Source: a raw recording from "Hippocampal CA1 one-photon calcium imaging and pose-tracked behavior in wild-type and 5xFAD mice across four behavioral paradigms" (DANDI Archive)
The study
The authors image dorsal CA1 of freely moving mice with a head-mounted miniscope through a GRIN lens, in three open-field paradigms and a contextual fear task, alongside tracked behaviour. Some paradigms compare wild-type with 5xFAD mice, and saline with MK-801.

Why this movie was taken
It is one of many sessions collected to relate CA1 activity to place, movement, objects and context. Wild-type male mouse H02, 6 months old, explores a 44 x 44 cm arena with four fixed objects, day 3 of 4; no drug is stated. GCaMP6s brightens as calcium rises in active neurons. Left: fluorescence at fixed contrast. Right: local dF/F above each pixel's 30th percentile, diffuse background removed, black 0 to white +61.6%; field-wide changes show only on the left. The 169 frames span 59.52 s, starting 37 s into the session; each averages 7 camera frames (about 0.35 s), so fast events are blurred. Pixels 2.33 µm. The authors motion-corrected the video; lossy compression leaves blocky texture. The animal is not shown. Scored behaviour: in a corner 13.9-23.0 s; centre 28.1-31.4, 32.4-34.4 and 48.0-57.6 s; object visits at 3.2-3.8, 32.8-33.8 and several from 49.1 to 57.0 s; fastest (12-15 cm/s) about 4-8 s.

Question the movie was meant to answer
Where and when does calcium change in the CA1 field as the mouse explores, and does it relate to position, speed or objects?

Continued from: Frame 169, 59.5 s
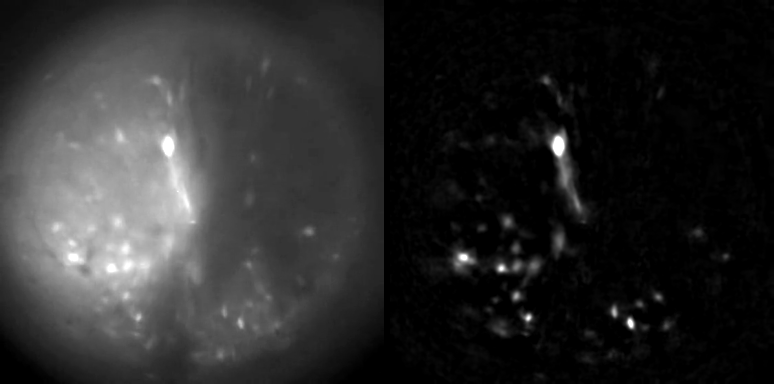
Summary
CA1 neurons signal in changing subsets, but several cells return. Spike bursts admit calcium, GCaMP6s brightens, and the signal falls over one to two seconds unless firing continues. Sparse at 0.0 s, activity peaks near 4.3 s as the mouse runs and quiets by 6.4 s. A border neuron bursts at 11.7 and 13.8 s with its probable dendrite. During the corner stay most of the active set turns over, with a dimmer-half neuron intense from 17.0 s. Just after centre entry, border cells flare together at 29.1 s. A border ring soma peaks at 32.9 s during an object visit and fades by 35.1 s. A border cell bursts at 36.8 s by the wall and corner; another at 42.9 and 44.6 s by the wall, lasting as a ring to 47.5 s. A low cell beside the border fires from 51.4 s, and the 11.7 s border neuron and its process return at 58.1-59.5 s. Place input and local inhibition, known from other work, could produce this turnover.

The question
Partly. Local calcium changes mainly in somata and processes along the border and low in both halves of the field. Speed has the clearest relation: the field-wide glow rises and falls with it (rank correlation 0.73 over 2 s means; none of 29 circular time shifts matched it), and it is lowest during the slow corner stay. Local transients follow speed less closely, and strong bursts occur at low speed. No object response appears: three visits to one object (3.2, 32.8 and 52.5 s) recruit ensembles no more alike (map correlations 0.07-0.24) than random moments (median 0.14, 95th percentile 0.40). Position remains open. Centre entries (29.1 and 48.2 s) coincide with bursts in different cells, strong bursts also occur by the wall (36.8, 42.9 s), and scored zones are too coarse, with too few matched passes, to show place fields.

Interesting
1. The whole field brightens with running, by about 15% between the slowest and most active periods. Five other sessions, four other mice or days included, show the same sign (0.43-0.84). Speed-modulated place cells (PMC6989659) and interneurons (PMC10808551) could add up as neuropil and out-of-focus light. But bright and dim tissue change by nearly the same fraction, so blood volume or illumination is not excluded. I am confident of the relation, unsure of its source. A calcium-insensitive fluorophore imaged beside GCaMP would separate them.

2. Single neurons return in different settings: the upper border cell by the wall and corner, then by the wall (11.0-17.0, 58.1 s); the probable ring cell in the corner and at an object (16.7, 32.6 s); a dimmer-half cell in the corner and at centre entry (17.0, 48.2 s); the lower-edge cell in separate bursts (23.4, 25.2, 33.3, 36.5 and 40.4 s). Zone labels therefore do not predict them; finer position, heading or broad fields might. Identity is fairly secure because the image does not drift. Tracked coordinates over the whole session, with shuffled controls, would test for place fields.

3. Active cells often give way to neighbours (10.6-11.3, 31.5 and 59.2 s). Close pairs hand over more often than shuffled identities predict, but they also rise together about twice as often, as shared scattered light would produce. Two-photon work found no clustering of place fields among neighbouring CA1 cells (PMC12933062). Local inhibition therefore remains a guess; demixed traces, then silencing interneurons, would test it.

